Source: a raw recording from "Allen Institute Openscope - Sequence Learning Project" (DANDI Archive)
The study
Head-fixed mice on a running wheel passively watch three 2 s greyscale natural movie clips (A, B, C) while two-photon microscopy images four visual cortical areas at two depths each. Random-order sessions come before and after training sessions with the fixed order A-B-C. The study asks whether cortical neurons come to predict a learned sequence, and whether several areas do so.

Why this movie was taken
It is one of many recordings, an excerpt not chosen for what it shows. It covers repeats 82-92 of 500 in a training session with no earlier one on record, about 8 min in. Awake female mouse 687158, 127 days old, Cux2-CreERT2;Camk2a-tTA;Ai93(TITL-GCaMP6f); anteromedial visual cortex (AM), 175 µm deep. GCaMP6f in upper-layer excitatory neurons brightens when a cell fires. Left: fluorescence. Right: the same field as dF/F against each pixel's median in this clip, black 0%, white +71%; decreases are not shown, and flickering speckle is noise. 142 frames over 59.32 s, about 0.42 s apart, each averaging 4 raw frames; motion-corrected, shrunk and smoothed. Pixels 1.21 µm. Clips run back to back: A began at -1.2 s, B at 0.8 s, C at 2.8 s, A at 4.8 s, and so on. Running speed is 0 throughout.

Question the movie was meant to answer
Which cells, if any, change in brightness during the repeated sequence, when, and is there any relation to the clips?

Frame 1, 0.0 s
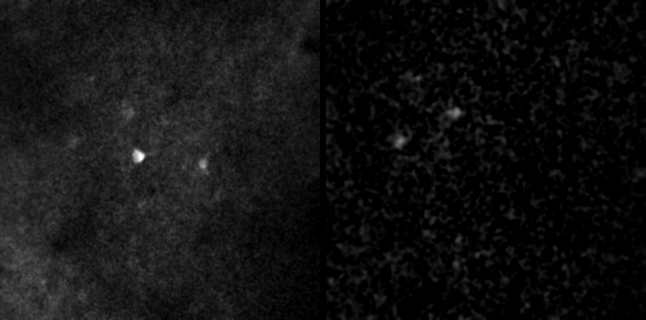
This is a patch of layer 2/3 in the anteromedial visual area (AM) of an awake, stationary mouse, where excitatory pyramidal neurons carry GCaMP6f. When such a cell fires, calcium enters through voltage-gated channels and binds the sensor, which brightens within tens to hundreds of milliseconds and fades over roughly a second, so each flash is a delayed, smeared report of spiking. AM is a higher visual area fed by primary visual cortex, thalamus and other cortical areas. Upper-layer firing is typically sparse, with local inhibition helping to keep most cells quiet. The fixed A-B-C order lets us ask whether any cell fires at a consistent point in the 6 s cycle; one occurrence cannot separate a clip response from spontaneous firing, nor either from prediction.

Now, about 1.2 s into clip A, two cells are modestly above their own medians: a dim soma just above the brightest cell and another further to the side. Both have probably fired recently, though when they began is unseen. The brightest cell and its neighbour across the field show no dF/F rise, so their brightness is near their usual level and may reflect sensor content or sustained activity. Other cells show no clear rise above the noise.

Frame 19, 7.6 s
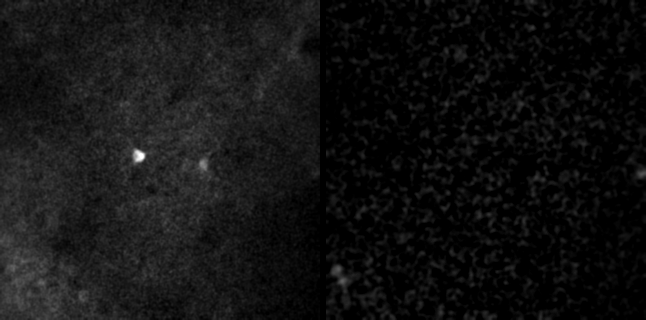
Different neurons fire briefly, mostly one at a time, with little repetition so far. The side cell active at the start falls to a trace by 1.3 s, but the soma above the brightest cell keeps brightening until 0.8 s, so it fired on through late A, and is at its median by 1.7 s. Calcium clearance and its release from GCaMP6f explain these declines. A lower-corner soma begins to rise at 0.4 s, late in A, peaks at 1.3 s, 0.5 s into B, and is dark by 2.1 s; B's onset therefore did not start its firing. A second lower-corner soma rises weakly late in C, at 4.2-4.6 s. A weaker rise appears just below the brightest cell at 6.7 s, at the switch from A to B, when the side cell is only faintly up and the soma above stays dark.

At 7.6 s, 0.8 s into the next B, the 1.3 s cell is not elevated; faint rises nearer the edges come from other sites, possibly cells. Unreliable visual responses or spontaneous firing both fit. The brightest cell remains near its median.

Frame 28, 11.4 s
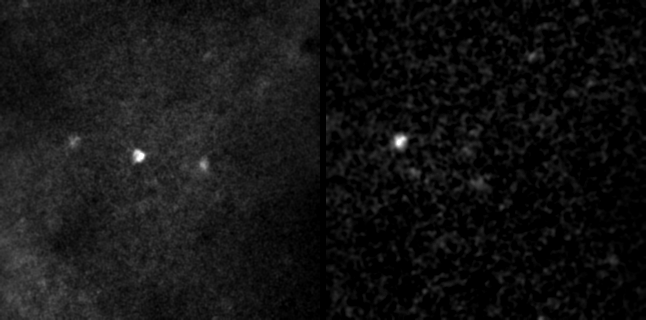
Two neurons start firing almost together after a quiet stretch, then follow separate courses. Neither is elevated at 8.8 s, as C begins. By 9.3 s, the side cell that was active at the start is strongly up, and the cell just below the brightest one is moderately up. The first nearly fades by 10.1 s, climbs again by 10.9 s and is strong at 11.4 s, 0.6 s into A, so it probably fired two bursts. The lower cell instead keeps climbing until 10.5 s, 1.7 s into C, then fades to a faint trace, suggesting firing prolonged through most of C. A third soma, toward the upper corner, rises more briefly at 9.7 s.

The shared rise could be a response to C's onset or common input, but neither cell of the pair rose in the previous C. The lower cell is probably the one that rose at the A-to-B switch at 6.7 s, and the side cell was active in the first A, which argues against strict preference for one clip. The second burst's rise is already visible about 0.1 s into A, so its spikes may have begun late in C; one cycle cannot separate prediction from spontaneous firing.

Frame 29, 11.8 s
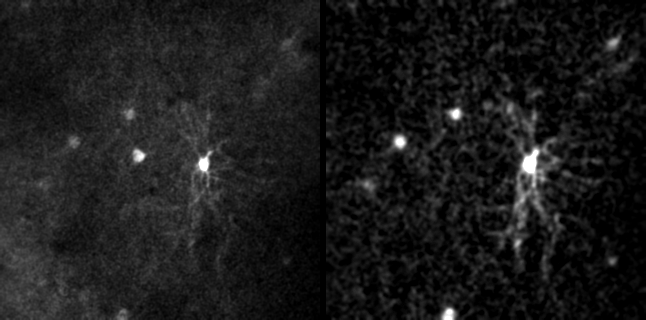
The brightest cell's neighbour has fired a strong burst, the largest event so far. It sat at its median at 11.4 s; by 11.8 s, 1.0 s into A, its soma is at or above the top of the dF/F scale and calcium fills dendrites radiating from it. Spikes probably back-propagated into these branches and opened voltage-gated calcium channels there; local dendritic spikes may have added to it.

Other neurons rise in the same interval: a soma above the brightest cell, one at the lower edge and, more weakly, one toward the upper corner. The side cell that restarted at 10.9 s remains strongly active. The brightest cell stays at its median, which argues against tissue movement as the cause.

The soma above is probably the one active 1.2 s into the first A, when the side cell was also up, so the two have now been active together in A twice. The soma above stayed dark throughout the intervening A. Unreliable response to A or shared spontaneous input both fit.

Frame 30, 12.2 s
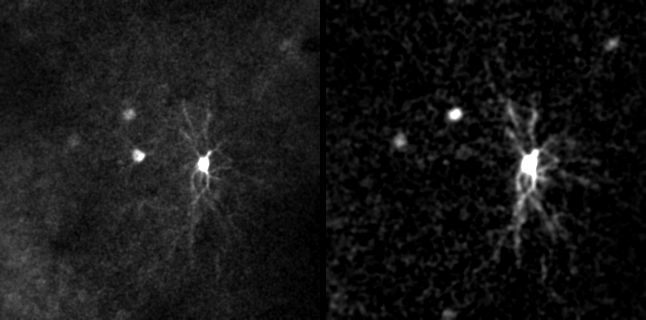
The group that rose together is now separating: two neurons hold their calcium while others let it fall, 1.4 s into A. The brightest cell's neighbour stays at or above the top of the scale in its soma and thick proximal dendrites. It has probably kept firing, although a very large calcium load still clearing would look similar because saturation hides any decline. Some of its farther, finer branches are fading while the proximal ones remain clear, which fits faster calcium clearance in thin processes with more membrane per volume.

The soma above the brightest cell is as strong as before or slightly stronger, so it has probably fired again since its rise. In contrast, the lower-edge cell drops from a strong signal to a faint one, and the cell that restarted at 10.9 s dims sharply, so their firing has probably slowed or stopped. The overlapping rise could still reflect common input, with each cell's own inputs and inhibition setting how long it fires.

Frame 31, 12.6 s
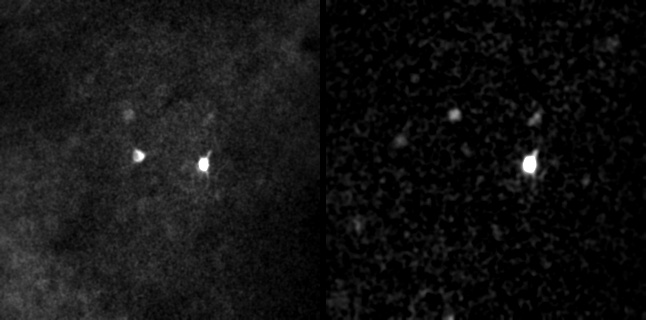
The large burst is ending, and calcium is leaving the neuron's dendrites much faster than its soma. Within 0.4 s most branches of the brightest cell's neighbour have sunk into the noise, leaving a short proximal stub and a patch in line with one upper branch, while the soma stays at or above the top of the scale. Such a quick collapse suggests that strong firing lasted until about 12.2 s, then slowed or stopped. Thin dendrites probably empty first because pumps act on little volume; the soma holds a larger load, though continued weak firing there is possible. The surviving patch may be slower-clearing or locally active dendrite, or a part of another cell overlapping the branch.

The soma above the brightest cell also dims to a moderate level, and the upper-corner cell is lost in the noise. The cell that restarted at 10.9 s is only faint. These declines come 1.8 s into A, before B begins, so the switch to B cannot have caused them; changing content within A, inhibition or the end of spontaneous input could.

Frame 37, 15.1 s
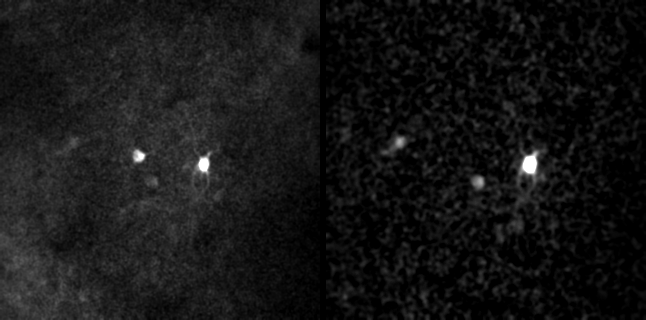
The pair of neurons that rose early in the last C is rising again about one cycle later, the clearest hint of recurrence so far. The soma to the side of the brightest cell is faintly up at 14.7 s and clear by 15.1 s; the one just below the brightest cell joins by 15.1 s, 0.3 s into C. A response to C or shared input fits, though they seemed quiet in the first C viewed. The side cell's start lies too close to the switch, given frame averaging, to call prediction.

The brightest cell's neighbour fires a second burst. Its soma shrinks and dims until 13.9 s, supporting calcium clearance after the first burst, then climbs at 14.3 s, before C. By 14.7 s calcium again fills its dendrites, probably through back-propagating spikes. Having fired in A and now from late B, it shows no single preferred clip.

Another soma at the side edge flashes at 13.9 s, 1.1 s into B, and fades by 14.7 s.

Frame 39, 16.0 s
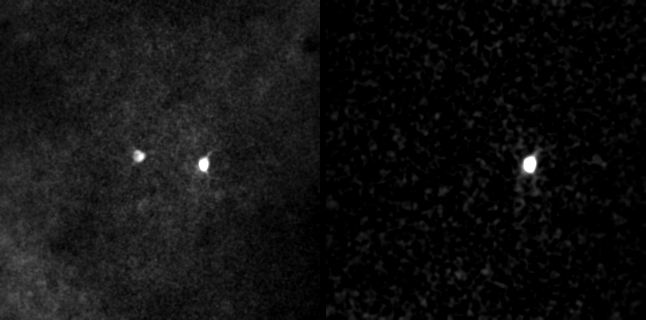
The pair that rose at C's onset has stopped firing after only a brief response, while the brightest cell's neighbour stays active. By 15.6 s, 0.7 s into C, the side cell is fading and the cell below the brightest one is almost gone; both are near the noise by 16.0 s. In the previous C the lower cell kept climbing until 1.7 s in, so the recurrence is of a rise near C's start, not of its strength or time course. A variable response to C or coincident spontaneous firing could explain this.

The neighbour's dendrites nearly empty by 15.6 s, then its upper stub and faint lower branches return at 16.0 s and its soma enlarges slightly. A few new spikes probably refilled them, with no clip change to trigger it.

The brightest cell stays within its usual fluctuation, so it takes no visible part in either event.

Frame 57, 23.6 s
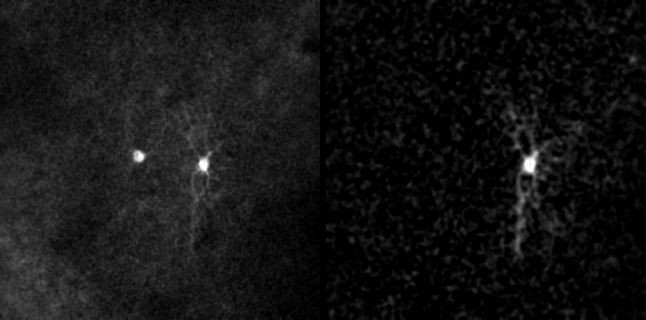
The brightest cell's neighbour has started a fresh burst after recovering from the last, and the pair below and beside the brightest cell has probably risen in C for a third cycle running. The neighbour's dendrites are empty and its soma smaller by 17.2 s; the soma fades by 18.5 s, stays weakly up at 19.8 s and is close to its median by 21.0 s. By 23.6 s, 0.7 s into A, calcium fills its dendrites above and below while the soma is less saturated than at 16.0 s. Thin branches probably load quickly from recent back-propagating spikes, before the soma accumulates its peak. This resembles the burst 1.0 s into A at 11.8 s, but the intervening A brought no comparable event, so any response to A is unreliable.

The cell below the brightest one is quiet as C begins, rises by 21.5 s, 0.6 s in, and peaks strongly at 22.3 s, 1.4 s in; the side cell, its probable partner, is only faintly up. Both are quiet by 23.6 s. The lower cell has now begun to rise 0.2-0.6 s into three successive C clips, though its peak came anywhere from 0.2 to 1.7 s in. A response to early C of variable length fits, but the first C viewed brought none.

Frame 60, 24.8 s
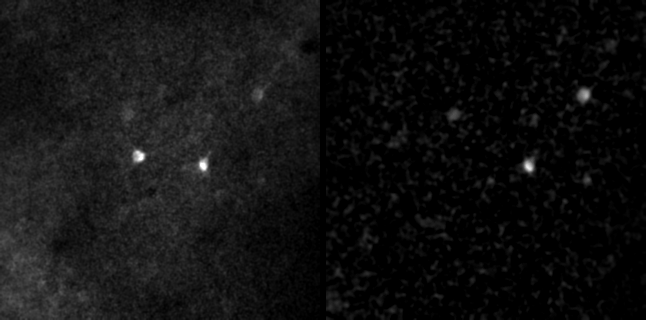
The burst in the brightest cell's neighbour is ending, while two other neurons become active late in A. The neighbour's soma is largest and brightest at 24.0 s as its dendrites already fade, and at 24.4 s they are in the noise while the soma stays saturated. This order supports fast loading and emptying of thin branches. By 24.8 s the soma is smaller and dimmer, so strong firing probably stopped around 24 s.

A soma just above the brightest cell, probably the one active 1.2 s into the first A and 1.0 s into A at 11.8 s, rises moderately at 24.0 s, again about 1.1 s into A, and stays weakly up. This strengthens its link to mid-A, but it was dark in two of the intervening A clips, so any response is unreliable.

A cell toward the upper corner is weakly up at 24.0 s and strong by 24.8 s. It is not the upper-corner cell of 11.8 s, which lies about 70 µm away, but probably the one that rose early in C at 9.7 s. Its rise precedes B, so B's onset did not start it; late A content, shared spontaneous input or anticipation remain possible.

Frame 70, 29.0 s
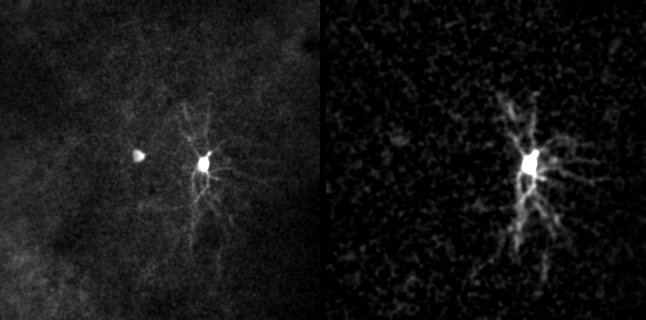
The brightest cell's neighbour has fired two more bursts, the second filling its dendrites far out from the soma. It had restarted by 25.2 s, 0.3 s into B, with a saturated soma and calcium in its proximal and some lower branches, and was still active at 25.7 s. The branches emptied by 26.1 s and the soma faded through C, so firing probably slowed or stopped. By 29.0 s, 0.1 s into A, calcium fills upper, lower and side branches, which fits a dense run of back-propagating spikes. They were empty at 28.6 s, late in C, so the burst began close to the switch. Earlier A bursts appeared 0.7-1.0 s in, so this timing weakens a fixed A response; prediction and spontaneous bursting stay unresolved.

The soma above the brightest cell is silent by 25.2 s and the other late-A cell by 26.1 s. At 28.2 s, 1.3 s into C, a soma well below the brightest cell rises alongside a stronger lower-corner cell and a weaker upper-edge cell; another lower-corner cell follows at 28.6 s. The C-recurring pair, about 50 µm away, stays dark this time. All have faded or vanished by 29.0 s, consistent with brief shared input or coincidence.

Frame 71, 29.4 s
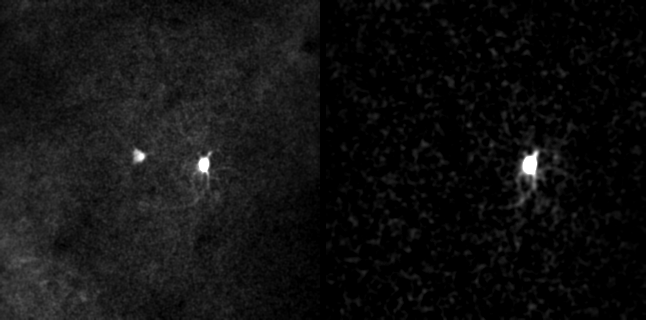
The burst in the brightest cell's neighbour was short, and strong firing has probably already slowed or stopped, only 0.6 s into A. Its upper and side branches and the far lower ones sink into or near the noise within about 0.4 s. The soma stays saturated at roughly the same size, with its short upper stub still bright and calcium lingering faintly in the proximal lower branches. This repeats the fast emptying of thin dendrites seen after earlier bursts. The lower remnant may be slower-clearing calcium or a few further spikes, and soma saturation hides which.

The dendritic peak has therefore passed before the 0.8-1.0 s point at which earlier A bursts were seen, further weakening a response locked to one moment in A. No other cell clearly rises and the brightest cell stays near its median, so unlike at 11.8 s this burst recruits no visible group. Input specific to this cell or its own bursting fits better than a shared drive, though weak firing elsewhere could go undetected.

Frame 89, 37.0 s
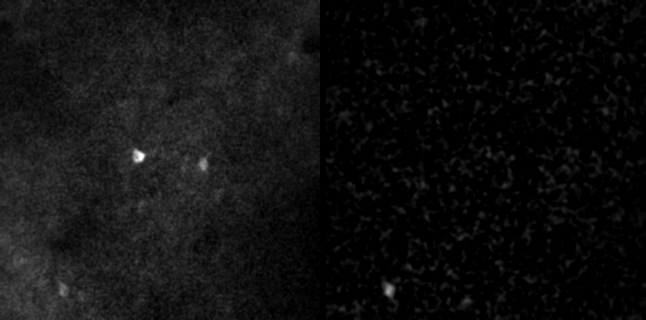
The neighbour of the brightest cell winds down to its usual level over a full cycle, without another burst that visibly fills its dendrites. They are empty by 30.3 s, but its soma stays saturated through 32.0 s, swelling slightly at 31.6 s, then fades in C and is back near its median by 35.8 s. This outlasts the roughly one-second decay expected after a brief burst, so the soma probably carried a very large calcium load or fired some further spikes. It is silent throughout the next A, which again argues against a reliable A response.

The upper-corner cell of 11.8 s is faintly up from 29.9 to 30.7 s, and the soma above the brightest cell joins at 30.7 s, 1.8 s into A, perhaps a weak return of that group; the soma above is dark throughout the next A. The C-recurring pair shows no rise at any time in this C or the last, weakening that link.

A lower-corner cell rises at 36.6 s, 1.7 s into A, and peaks at 37.0 s, just after B begins, so B's onset did not start it. It is not the cell that flashed around the first B, but probably the one that rose late in C at 4.2-4.6 s.

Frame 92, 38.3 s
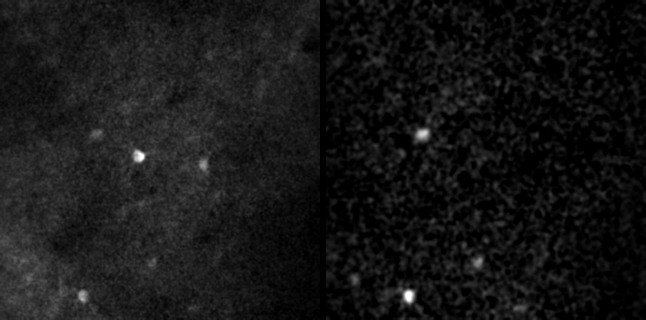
Several neurons begin firing together mid-B after a nearly silent second. The lower-corner cell active at 37.0 s is faint by 37.4 s and lost in the noise by 37.9 s, so its firing was probably brief. Between 37.9 and 38.3 s, 1.4 s into B, a different soma close beside it rises very strongly. A soma to the upper side of the brightest cell, away from its bright neighbour, also rises strongly, and one well below it moderately; weaker rises near the lower and side edges may be further cells.

Shared input, either from content within B or from a spontaneous network event, fits this near-synchrony. B's onset is too early to be a likely direct trigger, and one such event cannot show clip locking. The upper-side soma lies about 29 µm from the side member of the C-recurring pair, which stays dark, so it is a different neuron, active here for the first time. The pair, the brightest cell and its neighbour show no rise, so the drive did not visibly recruit every cell.

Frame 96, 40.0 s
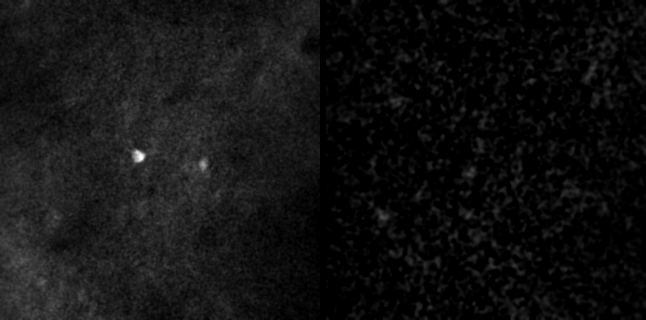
The mid-B activity passes through a small, changing set of neurons and then ends about 0.6 s into C. The lower-corner soma has collapsed to a trace by 38.7 s and the cell well below the brightest one is faint, so both probably fired only briefly. The upper-side soma instead climbs to the top of the scale, 1.8 s into B, suggesting further spikes. A soma beyond the brightest cell's neighbour joins by then and is stronger at 39.1 s, 0.2 s into C, with a weaker cell below it. Both strong signals fall to or near the noise by 39.5 s; such a fast fall fits small calcium loads clearing after firing stops, perhaps helped by inhibition.

Because these rises began in B, C's onset did not start them. Neither member of the C-recurring pair rises as this C begins, further weakening that link. At 40.0 s no cell is clearly active; the brightest cell and its neighbour show no rise.

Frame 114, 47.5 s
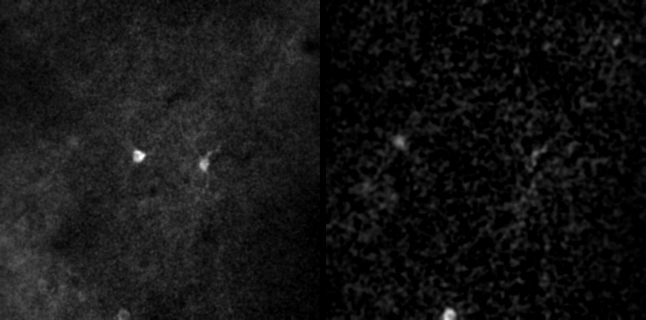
Shared firing returns in early A after several quiet seconds, with the brightest cell's neighbour again taking part. Before that, single sites rise briefly: a lower-edge soma weakly at 40.8 s, as A begins, a soma above the gap between the two brightest cells at 41.2 s, a faint lower-corner patch at 42.5 s, and a soma to the side of the neighbour at 44.6 s, late in B. Nothing clear rises through C, so the C-recurring pair again gives no sign there.

By 47.5 s, 0.6 s into A, calcium faintly lights the neighbour's upper and lower branches while its soma is only modestly up. As at 23.6 s, this suggests a burst caught early, with thin dendrites loading first. The lower-edge soma is strongly active, its sensor leaving the nucleus dark, and the side cell of the C-recurring pair is moderately up.

The neighbour, this lower-edge cell and this side cell were also up together 1.0 s into A at 11.8 s, so part of that group has recurred. This favours a loose, unreliable link to early A, but the neighbour's skipped A clips and B bursts leave spontaneous shared input possible.

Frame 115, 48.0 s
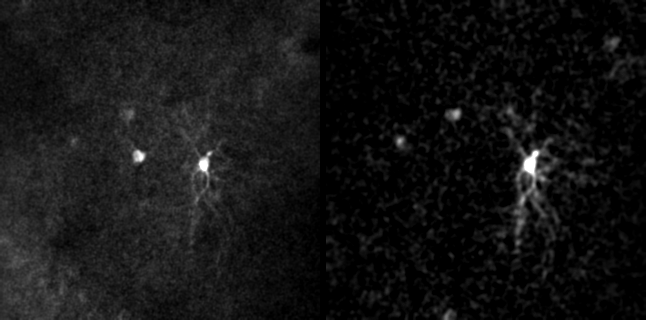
The neighbour's burst has developed fully, and most of the group seen 1.0 s into A at 11.8 s is now active again, 1.2 s into A. In 0.4 s its soma goes from a modest rise to saturation and calcium fills upper and lower dendrites far out, supporting the earlier reading of a burst caught early. Continued back-propagating spikes probably drive this.

The soma above the brightest cell was dark at 47.5 s and is now moderately up, matching its timing 1.2 s into A at 0.0 and 24.0 s. An upper-corner cell is faintly up, as at 11.8 s. The lower-edge cell is already fading while the others rise, also echoing that event, when it dropped out first. The side soma stays moderately up, and the brightest cell shows no rise.

A recurring group with similar timing strengthens an A-related drive, most convincingly for the soma above. Skipped A clips still make it unreliable, and a spontaneously recurring ensemble remains possible.

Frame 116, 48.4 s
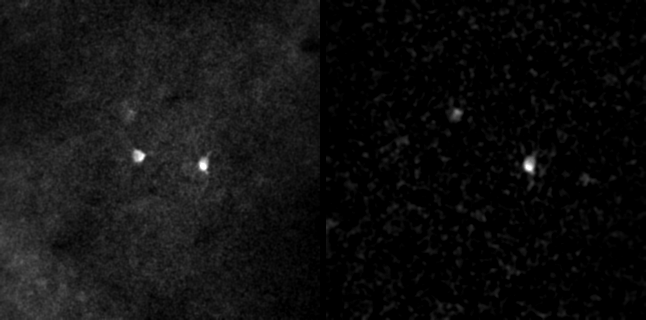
The group that rose together in A is switching off almost at once, 1.6 s into the clip. The burst in the brightest cell's neighbour has ended: within 0.4 s its dendrites empty to a faint proximal trace, and its soma shrinks and dims until only its lower part is near the top of the scale. After the burst at 11.8 s the soma stayed saturated while the branches emptied, so this burst was probably shorter and left a smaller calcium load.

The soma above the brightest cell dims but remains faintly up, while the side, lower-edge and upper-corner cells are lost in the noise. The brightest cell keeps its usual brightness, so a large focal shift is unlikely to explain the fall. Because this collapse precedes B, as at 12.6 s, the switch to B cannot have caused it. Fading shared input or recruited inhibition, from A's content or a spontaneous event, could explain it.

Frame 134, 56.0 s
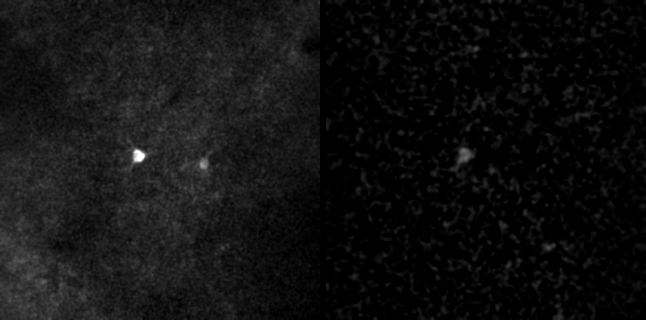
The brightest cell, near its median throughout, has had its first clear activity rise. It shows no rise at 54.3 s; by 54.7 s, 1.8 s into A, its soma is moderately up and calcium faintly marks several short dendrites. At 55.1 s, 0.2 s into B, the soma reaches the top of the scale and the branches are clearer, probably from back-propagating spikes. By 55.5 s the branches have emptied and the soma has fallen sharply, and at 56.0 s it remains weakly up, which fits a short burst followed by slower somatic clearance. Its sensor therefore is not saturated, and because its baseline is high, its absolute rise is large. Its neighbour does not brighten with it, which argues against a focal shift.

The rise began in A, before B, but nothing similar appeared in earlier A clips, so spontaneous firing or a rare response fits better than a reliable one.

The neighbour's soma was only faint by 49.6 s and near its median by 50.9 s. A soma to its side peaks at 49.2 s and another, above and to the side of the brightest cell, at 50.5 s, both in B. The A group shows no clear rise at any point in this A, nor does the C-recurring pair in the C before it.

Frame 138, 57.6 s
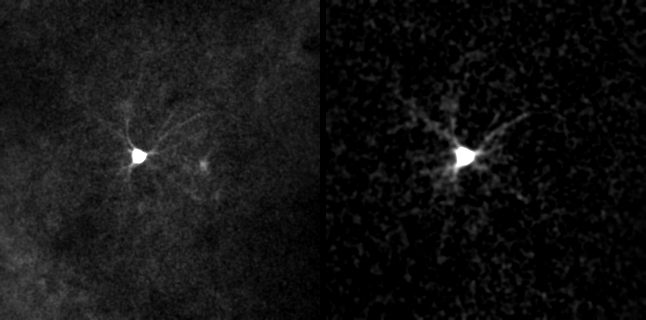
The brightest cell now fires its strongest burst of the movie, with a weak restart followed by a steep escalation. Its soma fades further at 56.4 s, so the first episode was clearing. At 56.8 s a ring of cytoplasm around a darker nucleus brightens, with a hint of one upper branch. By 57.2 s the soma is saturated, and by 57.6 s it is larger still, with calcium reaching far along several branches. Continued back-propagating spikes probably drive this, and so large a rise confirms that the sensor had ample range left despite its high baseline.

The restart coincides with the switch to C, too early to be a likely response to C's onset, whereas the surge 0.4-0.8 s into C could be visually driven. No comparable event was seen in earlier C clips, so spontaneous bursting or a rare response fits better than learned prediction.

A round patch above it is faintly up, possibly the A-linked soma or overlapping dendrite. The neighbour shows no rise.

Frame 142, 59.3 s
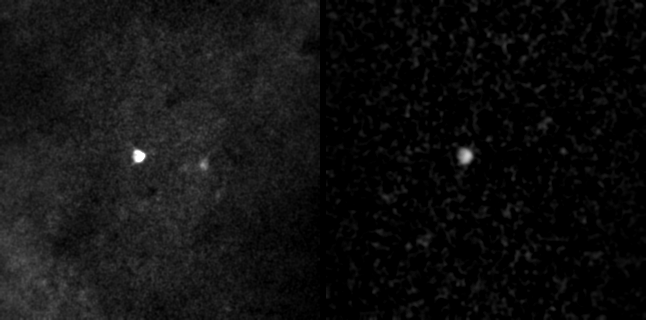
The brightest cell's burst has ended and the neuron is clearing its calcium, with no new firing visible in the patch. Its dendrites empty within about 0.4 s of 57.6 s, by 1.3 s into C, so strong firing probably stopped before A. The soma loses its load more slowly: its saturated area shrinks through 58.5 s, and by 59.3 s, 0.5 s into A, it is only moderately up. This smooth decline across the switch shows no added response to A's onset. The round patch above vanished with the branches, which favours overlapping dendrite, though a weakly active soma could fade as fast.

The neighbour and the A-linked cells show no clear rise, but the clip ends before their usual 0.7-1.2 s window. Over ten cycles, the best case for a clip relation is an unreliable mid-A tendency in the soma above the brightest cell and its companions. Spontaneous firing remains possible, and nothing here demonstrates learned prediction.

